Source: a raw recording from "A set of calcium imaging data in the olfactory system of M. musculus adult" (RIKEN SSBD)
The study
The authors use in vivo two-photon GCaMP imaging at several levels of the adult mouse olfactory system, comparing activity during nasal airflow (natural breathing, artificial sniffing or continuous flow) and during odors at several dilutions.

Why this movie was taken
It is one of a series of odor trials, not chosen for what it shows. A living, tracheotomized mouse receives artificial sniffing (one cycle per 0.6 s, inferred) and acetophenone 1:100 (dilution inferred from the file name). GCaMP3 is imaged in olfactory bulb mitral/tufted cells (dendrites in glomeruli, inferred). Both panels show the same 509 x 509 µm field. Left: fluorescence, gray, fixed contrast. Right: dF/F against the mean of 48-53 s; black no change, red to yellow to white increase, blue to cyan decrease. 88 frames, 0.429 s apart (3-frame running mean), cover 39.9-77.3 s of an 81 s recording. Odor time is not recorded; onset near 55 s is inferred from other trials in the series, offset unknown. No motion or bleaching correction; detector offset not subtracted. Single sniffs are not resolved; fast flicker or banding may be aliasing.

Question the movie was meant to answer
Does fluorescence change around the presumed odor time, where in the field, in which direction, and for how long?

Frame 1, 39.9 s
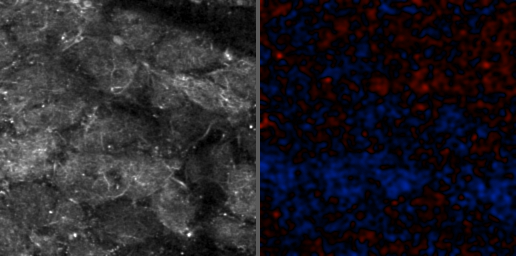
Each rounded patch of neuropil here is probably a glomerulus, where the axons of sensory neurons that share one odorant receptor meet the apical dendritic tufts of mitral and tufted cells. GCaMP3 in those output neurons brightens as calcium enters during firing and synaptic drive. Fine dendrites run through and between the tufts, and the dark gaps are probably unlabelled periglomerular cell bodies and blood vessels, including a broad vessel-like strip along one edge of the field.

In other work, acetophenone activates only the glomeruli whose receptors bind it, while periglomerular and short-axon cells can inhibit others, so this trial could produce increases, decreases or both. Airflow itself can also drive sensory neurons, which are mechanosensitive, so the tracheotomized mouse's artificial sniffs may already pace the mitral/tufted cells.

At about 15 s before the presumed odor, the network is near its resting level: dF/F is weak, and no glomerulus stands out as a unit. The faint decrease forms a band cutting across several glomeruli and the gaps between them, with a weak increase elsewhere. A band that ignores glomerular borders more likely reflects scan lines sampling different sniff phases, or slight tissue movement, than selective inhibition. Resting brightness differs among glomeruli, which may reflect indicator expression or depth as much as activity.

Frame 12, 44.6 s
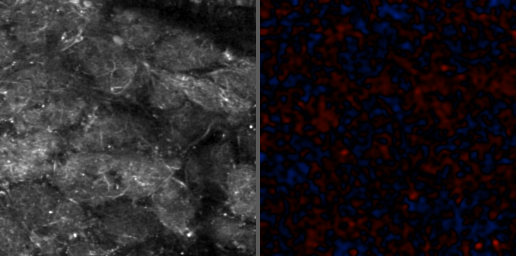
The mitral/tufted network stays at its resting level, about 10 s before the presumed odor, and no glomerulus holds a response. The earlier band of decrease is gone within about a second. At 40.8 s, part of the broad, bright glomerulus low in the field, where that decrease had been strong, shows a weak increase instead, but this largely fades by 41.6 s. The glomerulus beside the vessel-like strip then dips as a unit by about 6-8% at 41.6-42.0 s, and is slightly above reference a second later. Other traces are scattered and no larger than the frame-to-frame flicker.

Swings this fast argue against sustained inhibition. They could come from sniff-paced calcium in these dendrites caught at different phases, which would fit the band, or from brief spontaneous activity shared by sister tufts, which fits a dip that keeps to one glomerulus; this movie cannot separate them. The tufts and fine dendrites keep their arrangement, so there is no lasting shift of the imaging plane, and this flicker sets the level an odor response must exceed.

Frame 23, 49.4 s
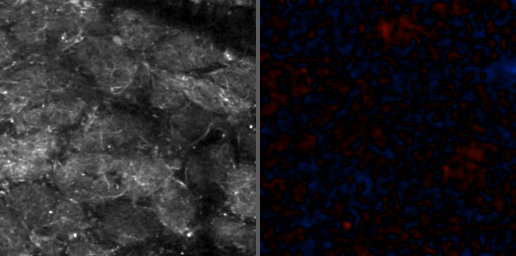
The mitral/tufted network has not yet answered an odor, as expected about 5 s before presumed onset, but its resting activity keeps fluctuating weakly in single glomeruli. The glomerulus beside the vessel-like strip lies below its reference at 46.3-46.8 s, then slightly above it at 48.5-49.4 s. A neuropil patch at the opposite margin does the reverse, and a dim glomerulus lower down is weakly raised by 49.4 s.

These patches roughly follow glomerular outlines and carry opposite signs, so a uniform brightness change explains them poorly. A 0.6 s sniff sampled every 0.43 s would appear as a false swing of about 1.5 s; the swing beside the vessel-like strip is slower than that, so aliased sniffing does not explain it well either. Spontaneous input shared by sister tufts, or local inhibition, is a reasonable guess. Slight tissue or vessel movement remains possible, especially where dim tissue exaggerates dF/F. The last two frames belong to the reference window, which shrinks their apparent change. An odor response must therefore exceed slow, glomerulus-sized drift as well as fast flicker.

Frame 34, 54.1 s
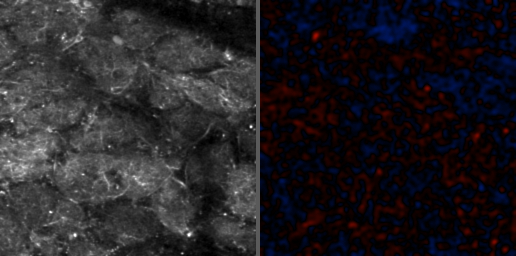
The mitral/tufted network still shows no odor response just before the presumed onset, but single glomeruli continue to drift on their own schedules. The glomerulus beside the vessel-like strip falls from above its reference at 49.4 s to below it at 51.1 s, partly recovers, and is low again at 54.1 s. The dim lower glomerulus is low from 51.9 to 53.2 s, then returns to near reference. The streaky, elongated glomerulus near the margin is raised at 51.1 s but lowered at 53.2-54.1 s.

This different timing strengthens the case for glomerulus-specific fluctuation: sister tufts probably share spontaneous sensory input or local inhibition. The tufts hold their positions, which makes gross movement unlikely, though small depth shifts or blood-flow changes remain possible. Because most of these frames form the reference, some highs and lows must balance. The lowered glomeruli at 54.1 s had already dipped earlier, so they are weak evidence for odor-evoked inhibition.

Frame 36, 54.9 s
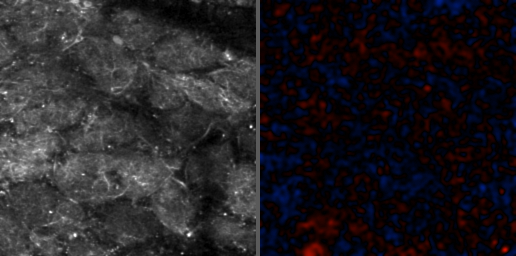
Mitral/tufted dendrites in one small part of the field may be starting to take up calcium, the first candidate odor response. By 54.9 s, two neighbouring patches low in the field, beside and below the compact glomerulus at the field's margin, rise above reference. The patch cut by the field edge is compact and stands out from the flicker at about 14%; it was near reference at 54.5 s. Its neighbour gains only about 5% and was already faintly raised at 54.1 s, so part of this rise may continue spontaneous drift. The compact marginal glomerulus beside them has not yet moved.

A local start would fit sensory axons with an acetophenone-sensitive receptor exciting their own tufts, but one frame cannot establish that. The three-frame averaging also blurs the onset by about 0.4 s, so the presumed odor time neither confirms nor excludes it.

Meanwhile, the glomerulus beside the vessel-like strip returns toward reference and the streaky one partly recovers, further weakening the case for odor-evoked inhibition there.

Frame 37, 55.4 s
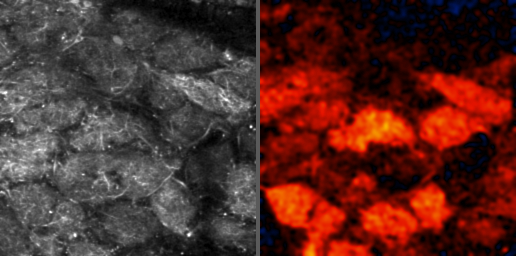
Mitral/tufted tufts in many glomeruli now take up calcium together, within one 0.43 s frame, in a clear response that is probably to acetophenone. The rise far exceeds earlier drift and follows glomerular borders. It is strongest, at about 45-50%, in the central glomerulus just above the broad bright one and in the small patch cut by the field edge that rose first. The compact edge glomerulus beside that patch, silent a frame ago, gains nearly as much. The streaky glomerulus and several low in the field join in, and some tufts brighten visibly in raw fluorescence.

The broad bright glomerulus barely changes apart from one small patch, and the one beside the vessel-like strip stays near reference, so a shared brightness change cannot explain this. Sensory axons carrying sensitive receptors probably excite their own tufts; in other work, high concentrations recruit many glomeruli. Weak input or local inhibition could hold the others back.

The streaky glomerulus's rise argues that its earlier dip was not odor-evoked inhibition. Frame averaging probably understates this first step and hides any finer order of recruitment.

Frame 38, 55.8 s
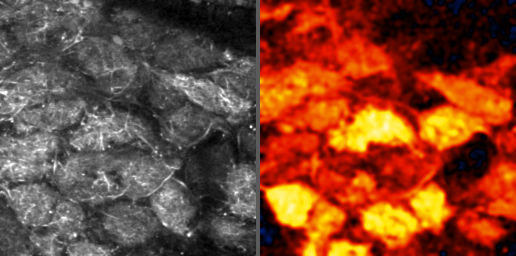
Mitral/tufted tufts are still loading calcium, and the response is both strengthening and spreading. The glomeruli that led at 55.4 s rise furthest, with the central and edge ones about doubling to roughly twice their resting fluorescence. The glomerulus just below the streaky one pulls clearly ahead of it, so neighbours are driven unequally. Receptor sensitivity probably sets much of this ranking, while continued sensory input and slow GCaMP3 kinetics could both prolong the climb.

A rounded glomerulus in the upper field that had scarcely responded now rises as a unit, and the broad bright one becomes weakly raised. Its near silence in the last frame was therefore a late or weak response, not lasting suppression. Weaker receptor binding or early inhibition could explain the delay, though scattered light from active neighbours may add to its faint rise.

Thin dendrites beside the tufts also brighten, perhaps carrying the excitation beyond them. The dim area beside the broad glomerulus and the glomerulus beside the vessel-like strip stay near reference, so recruitment is wide but still selective.

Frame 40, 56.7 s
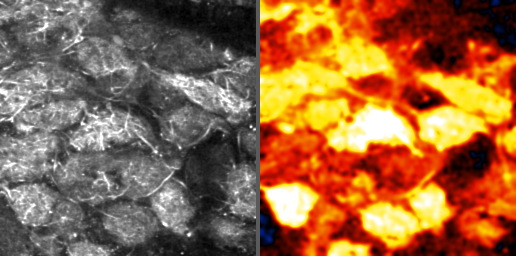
The mitral/tufted tufts are still gaining calcium, but their time courses are separating. The lower central and small round glomeruli climb to 56.2 s and then slow, while the streaky one makes most of its rise in that first step. The upper round glomerulus and its neighbours along that side keep climbing to 56.7 s, and a marginal glomerulus on the side opposite the edge one, only weakly raised before, becomes strongly active. The small glomerulus beside the edge patch instead declines as its neighbours stay high.

A shared rise-and-decay of the indicator cannot explain these differences alone. Receptor sensitivity, input adaptation and local inhibition probably shape each course. The central and edge glomeruli exceed the display range, so their peaks cannot be judged.

The broad glomerulus remains only weakly raised, now favouring weak drive over mere delay. The glomerulus beside the vessel-like strip begins a late, weak rise of about 16%, so it too probably receives some drive, although diffuse gain in nearby gaps suggests that out-of-focus light adds to it. The dim area alone stays near reference. Thin dendrites bordering the broad and central glomeruli brighten further.

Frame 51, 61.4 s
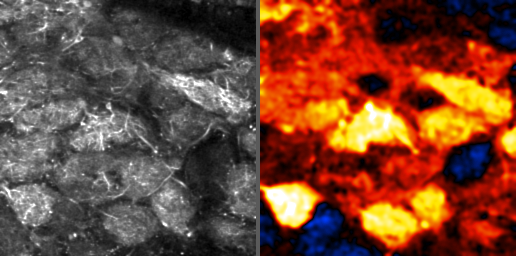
Glomeruli driven together are now parting: some mitral/tufted tufts hold their calcium while others lose it, and a few fall below reference. The streaky and edge glomeruli stay high and the central one eases slowly. In other work GCaMP3 fluorescence decays at 1-5 per second [PMC4630588], so nearly 5 s of elevated signal probably needs continuing input. The upper round glomerulus loses about half its gain by 58.4 s and two thirds by 61.4 s, and the one beside the vessel-like strip, up by about 20% at 57-58 s, is back at reference by 61.4 s. Adaptation or inhibition probably varies between glomeruli; odor offset alone explains this poorly.

The small glomerulus beside the edge patch loses most of its gain by 57.5 s, drops below reference by about 59.2 s and deepens. The dim area beside the broad glomerulus, never clearly excited, goes below reference from 58.4 s, and the bottom-margin glomerulus is also below it by 61.4 s. Their glomerular outlines point to synaptic causes but do not choose between delayed inhibition and reduced tonic drive; in other work, suppressed mitral/tufted glomeruli nearly always also lose glutamate input [PMC8059884].

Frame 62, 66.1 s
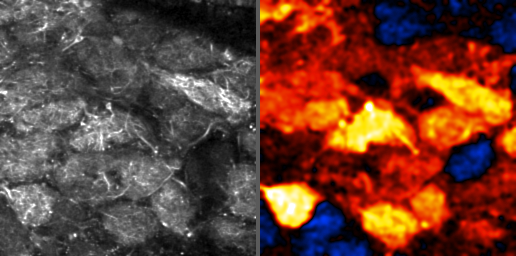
The mitral/tufted response is relaxing slowly and unequally, about 11 s after it began. The edge glomerulus stays near the top of the scale and the streaky one almost holds, while the central one eases slightly. The small round glomerulus, the one below the streaky one and the active marginal one lose more, about a third each. With no abrupt shared collapse, there is no clear sign of odor offset; lingering odor or continued sensory firing probably sustains the tufts, with differing adaptation or inhibition setting each decay.

The glomerulus beside the vessel-like strip, weakly raised early in the response and back at reference by about 61 s, dips from 63-64 s and is clearly below by 65.3-66.1 s. This is little deeper than its resting dips of 6-8%, but it lasts longer. A fall this late suggests lost tonic drive or slowly building inhibition rather than fast feedforward GABA. Vessel dilation, which can absorb light over seconds, or a spontaneous swing could contribute. The earlier lowered glomeruli remain low, so their decrease is sustained alongside neighbouring excitation.

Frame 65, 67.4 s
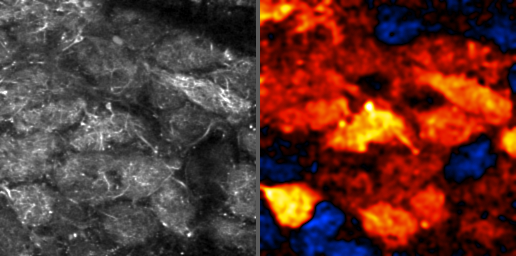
Excitation is now leaving many mitral/tufted tufts together, the first sign that their shared drive may be ending, about 12 s after the response began. The decline is slight until 67.0 s, then quickens by 67.4 s. The streaky glomerulus, which had nearly held its level, drops clearly, along with the one below it and the small round and lower central glomeruli. The central and edge glomeruli, still the highest, lose a similar share, so nearly all strongly driven tufts shed about a fifth to a third of their gain in this one step.

Such synchrony fits odor removal better than separate adaptation, with residual odor, continued firing and slow indicator decay leaving a tail. One marked step could still be a sniff-phase fluctuation, and frame averaging blurs its start.

A marginal glomerulus level with the broad bright one slips partly below reference, perhaps unmasking inhibition as its excitation wanes. The dim area and the lowered glomerulus beside the edge patch neither recover nor clearly deepen, so uniform dimming explains this poorly and their suppression outlasts the start of the decline.

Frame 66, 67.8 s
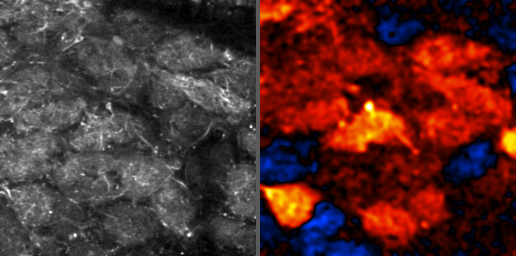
Excitation keeps draining from most driven mitral/tufted tufts, while one glomerulus clearly moves the opposite way. The streaky glomerulus, the one below it, the small round, the lower central, the central and the edge glomeruli all fall again, each losing another quarter to two fifths of its gain. A second shared drop without recovery favours fading odor drive over a single sniff-phase fluctuation, though offset is still inferred.

The oval glomerulus between the streaky one and the vessel-like strip was only weakly raised, but now doubles its gain to about 32% and brightens as a unit, visibly in raw fluorescence as well. This could be an off-response: its tufts may be released from inhibition as active neighbours quieten, or rebound after it. Delayed sensory input or a spontaneous event is also possible, and one frame cannot decide.

The marginal glomerulus level with the broad bright one sinks further below reference, now across most of its outline, consistent with inhibition outlasting excitation. The other lowered glomeruli stay low, so suppression is not ending with the excitation.

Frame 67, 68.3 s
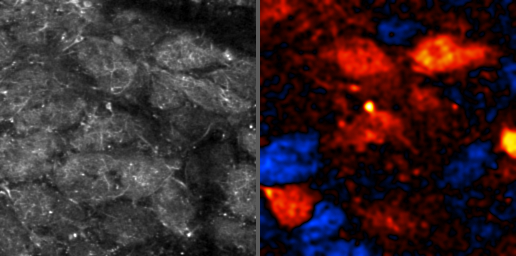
The odor drive to most mitral/tufted tufts now appears to have ended: in one 0.43 s step the streaky glomerulus falls to about reference, its lower neighbour and the low glomeruli keep only traces, and the central one loses most of its gain along with the thin dendrite leaving it. So fast a shared loss after 12 s of plateau makes odor offset more likely, with indicator decay now probably setting the pace.

The oval glomerulus brightens further, and the upper round one, which had faded during the response, now edges up as a unit, more visibly because its surroundings darken. The active marginal glomerulus opposite the edge one has also crept up since 67.0 s, from about 68 to 83%. Tufts that rise as the rest fall strengthen the off-response reading, by release from inhibition or rebound.

The marginal glomerulus level with the broad bright one deepens across its outline, perhaps offset inhibition or exposed suppression. A rounded spot about 14 µm across atop the central glomerulus, possibly a tufted cell body, stays high; somatic calcium may clear more slowly.

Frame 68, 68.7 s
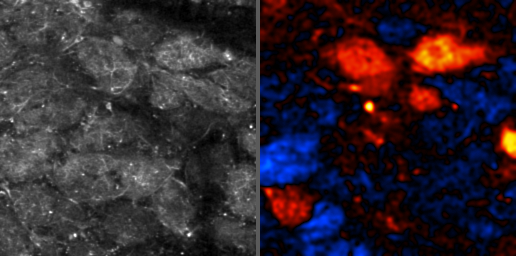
The mitral/tufted network is moving from the end of excitation to a weak undershoot, while a few glomeruli stay active or newly join. The central glomerulus loses most of its remaining gain, leaving its soma-like spot and a short dendrite-like strand, so calcium clears unevenly within it. The streaky glomerulus slips slightly below reference, as do several formerly excited areas and some gaps. Offset inhibition or lost tonic drive could explain this; brightness was nearly steady before the odor, so bleaching should add little, but a blood-volume change could add diffuse dimming.

The rounded glomerulus beside the streaky one, below the oval one, rises as a unit just as its neighbour falls. The oval and upper round glomeruli hold their gain. A small dim patch just below the upper round one, silent through the late odor response, is now raised by nearly 20%, so it is probably a separate glomerulus. These further risers support release from inhibition or rebound, though delayed sensory input remains possible.

The edge glomerulus keeps falling, from about 31 to 20%, whereas the active marginal one opposite stays above 80%; indicator decay alone should clear faster, so those tufts probably still receive input. The strongly lowered marginal glomerulus deepens only slightly.

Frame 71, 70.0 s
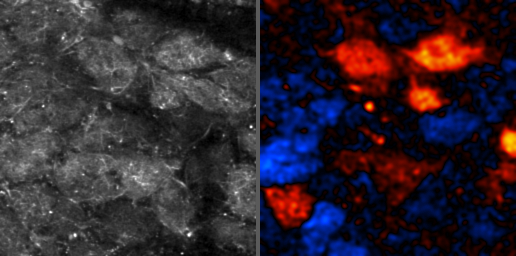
After the odor drive has probably ended, the mitral/tufted network sorts into glomeruli with a late gain and others with a growing undershoot. The rounded glomerulus beside the streaky one strengthens at each step to 70.0 s, and a thin dendrite-like process at its upper border brightens with it, while the oval and upper round glomeruli hold. Lasting over a second, these gains are more than flicker and fit release from inhibition or rebound; delayed sensory input remains possible.

The glomerulus below the streaky one, strongly driven earlier, falls below reference and by 70.0 s fills its outline. This sharpening favours offset inhibition or lost tonic drive over the diffuse dimming suspected at 68.7 s. The lowered marginal region also spreads into neuropil above it.

Part of the broad bright glomerulus becomes weakly raised from 69.1 s, peaks near 69.6 s, then eases slightly, so it may be a weak off-response or spontaneous drift. The soma-like spot keeps fading, consistent with slow clearance, while the edge glomerulus holds.

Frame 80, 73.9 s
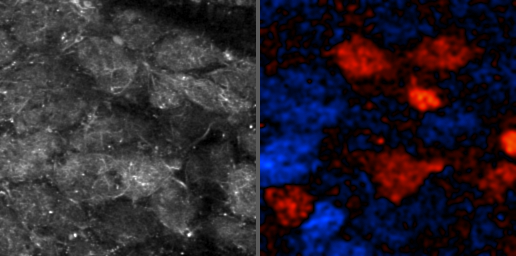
The network is slowly relaxing from its off-period activity, and each late riser keeps its own pace. Mitral/tufted tufts in the oval glomerulus lose more than half of their gain in steady steps from 70.0 to 73.9 s. The upper round glomerulus loses about a third and the one beside the streaky glomerulus only about a quarter. GCaMP3 decay alone would be faster and similar in all three, so remaining spikes or synaptic drive probably wane at different rates, as rebound or release from inhibition would allow.

The raised part of the broad bright glomerulus strengthens by 70.9 s and persists despite a dip at 73.4 s, so my suggestion of brief drift looks weaker. Because the gain stays in one half, this may really be two abutting glomeruli.

The soma-like spot has almost cleared, halving about every 1.7 s against roughly 0.4 s for the tuft below it, which supports slow somatic calcium removal. The lowered glomerulus below the streaky one lightens slightly, but the marginal one and its upper neighbours remain low. Suppression lasting this long suggests reduced tonic drive or prolonged inhibition, though a blood-volume change could add diffuse dimming.

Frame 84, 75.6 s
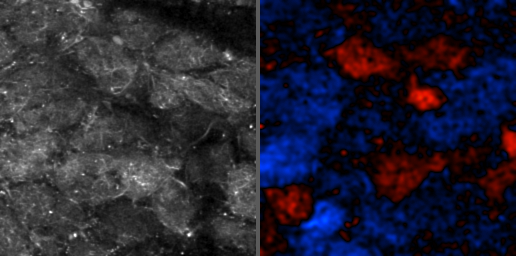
Most glomeruli that stayed active after the odor are losing calcium gradually, while suppression widens around them. Mitral/tufted tufts in the oval glomerulus are now only weakly raised, and the upper round one, the edge glomerulus and the active marginal one opposite it also lose a fifth to a third of what they had. The rounded glomerulus beside the streaky one drops at first, then steadies near 25%. The raised part of the broad glomerulus weakens at 74.7 s and stays lower to 75.6 s.

The streaky glomerulus, mostly near reference at 73.9 s, slips below it from 74.3 s, until its lowered area joins that of the glomerulus beneath it. Reduced tonic sensory drive after strong firing or slow inhibition could cause such a late undershoot, but spontaneous drift can be similarly large. Faint dimming also spreads low in the field and through gaps, where a blood-volume change or slight bleaching may contribute; the nearly steady brightness before the odor leaves bleaching little room. The rounded glomerulus and its attached process stay raised beside this dimming, so uniform loss cannot explain the whole pattern.

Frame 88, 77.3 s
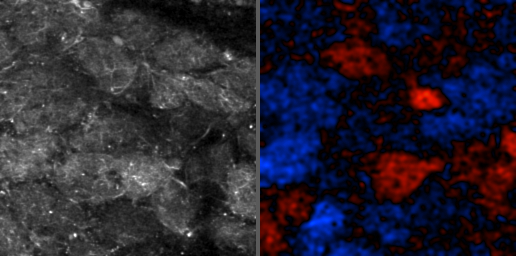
The network is not simply settling to rest: late activity fades in some glomeruli while others gain calcium about 9 s after probable odor offset. Mitral/tufted tufts in the oval glomerulus fall to patchy, near-reference signal, and the edge glomerulus and the upper round one weaken too. The raised half of the broad glomerulus dips until 76.4 s, then climbs to about 15% by 77.3 s, above its 75.6 s level.

Neuropil beyond it, including the dim area, also rises faintly from 76.4 s, and a patch below the edge glomerulus gains about 10%. These separate timings resemble the pre-odor drift, so spontaneous input or changing inhibition is a reasonable guess, and bleaching cannot explain gains.

The rounded glomerulus beside the streaky one barely changes, and the strongly lowered marginal area remains suppressed. The main excitation lasted from about 55 to 68 s, but recovery is still incomplete.

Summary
In each glomerulus, sensory axons that probably share one odorant receptor drive mitral/tufted dendritic tufts, while local interneurons can restrain them; GCaMP3 reports the resulting calcium. From 39.9 to 54.5 s the tufts showed only weak flicker and slow, glomerulus-sized drift of up to about 8%. Two patches beside and below the edge glomerulus rose at 54.9 s, and many glomeruli followed at 55.4 s, climbing unequally until about 56-57 s.

Excitation then split. Streaky, edge and central glomeruli held for about 12 s, the upper round one lost half its gain by 58.4 s, and others fell below reference. Different receptor sensitivity, adaptation and inhibition probably shaped these courses. A shared decline from 67.0 to 68.7 s suggests odor offset. The oval, upper round and rounded glomeruli then rose, with a small patch below the upper round one, while others undershot. Recovery was incomplete at 77.3 s.

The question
Yes, fluorescence changes around the presumed odor time. Increases dominate: a possible start at 54.9 s, clear by 55.4 s, widespread through 66.1 s, and mostly gone by 68.7 s. They follow glomerular borders across much of the field. Decreases are selective: the dim area, the small glomerulus beside the edge one and the bottom-margin one from about 58-61 s. The glomerulus beside the vessel-like strip is first weakly raised, by about 20% at 57-58 s, then lowered from 63-64 s. Late increases and undershoots last 5-9 s or more, some to the movie's end.

Two other acetophenone trials of the same field repeat the onset, the plateau, the decline, and nearly the same late map of gains and losses, whereas their pre-odor drift does not match. The pattern is therefore tied to the stimulus rather than to drift. The late dip beside the vessel-like strip is the exception, almost absent in one trial. Bleaching is a minor factor, since pre-odor brightness fell only about 0.5% per 10 s. Location and direction are answered clearly, but stimulus duration and cause only partly: odor times are unrecorded, there is no blank trial, and blood volume may add to weak decreases.

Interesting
1. Early excitation becomes suppression. The small glomerulus beside the edge one rises by 54.9 s, peaks near 56 s, is below reference by about 59 s and stays near -20% at 77.3 s; all three trials show the fall below reference. This may be brief sensory drive overtaken by inhibition, or loss of tonic input: in other work, suppressed mitral/tufted glomeruli nearly always lose glutamate input as well [PMC8059884]. The sequence is fairly certain, its mechanism is not. Imaging glutamate or sensory axon terminals, and local GABA receptor block, would test it.

2. At least three glomeruli gain calcium as the others lose it (67.4-70.0 s), in the same order in all three trials. They may be released from inhibition, or rebound. Mouse mitral/tufted glomeruli show such persistent, opposite off-responses in other work, where release from inhibition was also proposed [PMC13066794]. I am confident in the timing and fairly confident in an off-response; delayed sensory input remains possible. Varying odor duration with recorded valve times, alongside axon imaging, would separate these.

3. The marginal glomerulus level with the broad one is weakly excited early, by about 33%, then suppressed mainly after the decline begins, from 67.4 s through 77.3 s, again in all three trials. Offset inhibition or lost tonic airflow drive could explain it; confidence in either is low. Stopping airflow, blocking GABA receptors and imaging a calcium-insensitive marker would help.

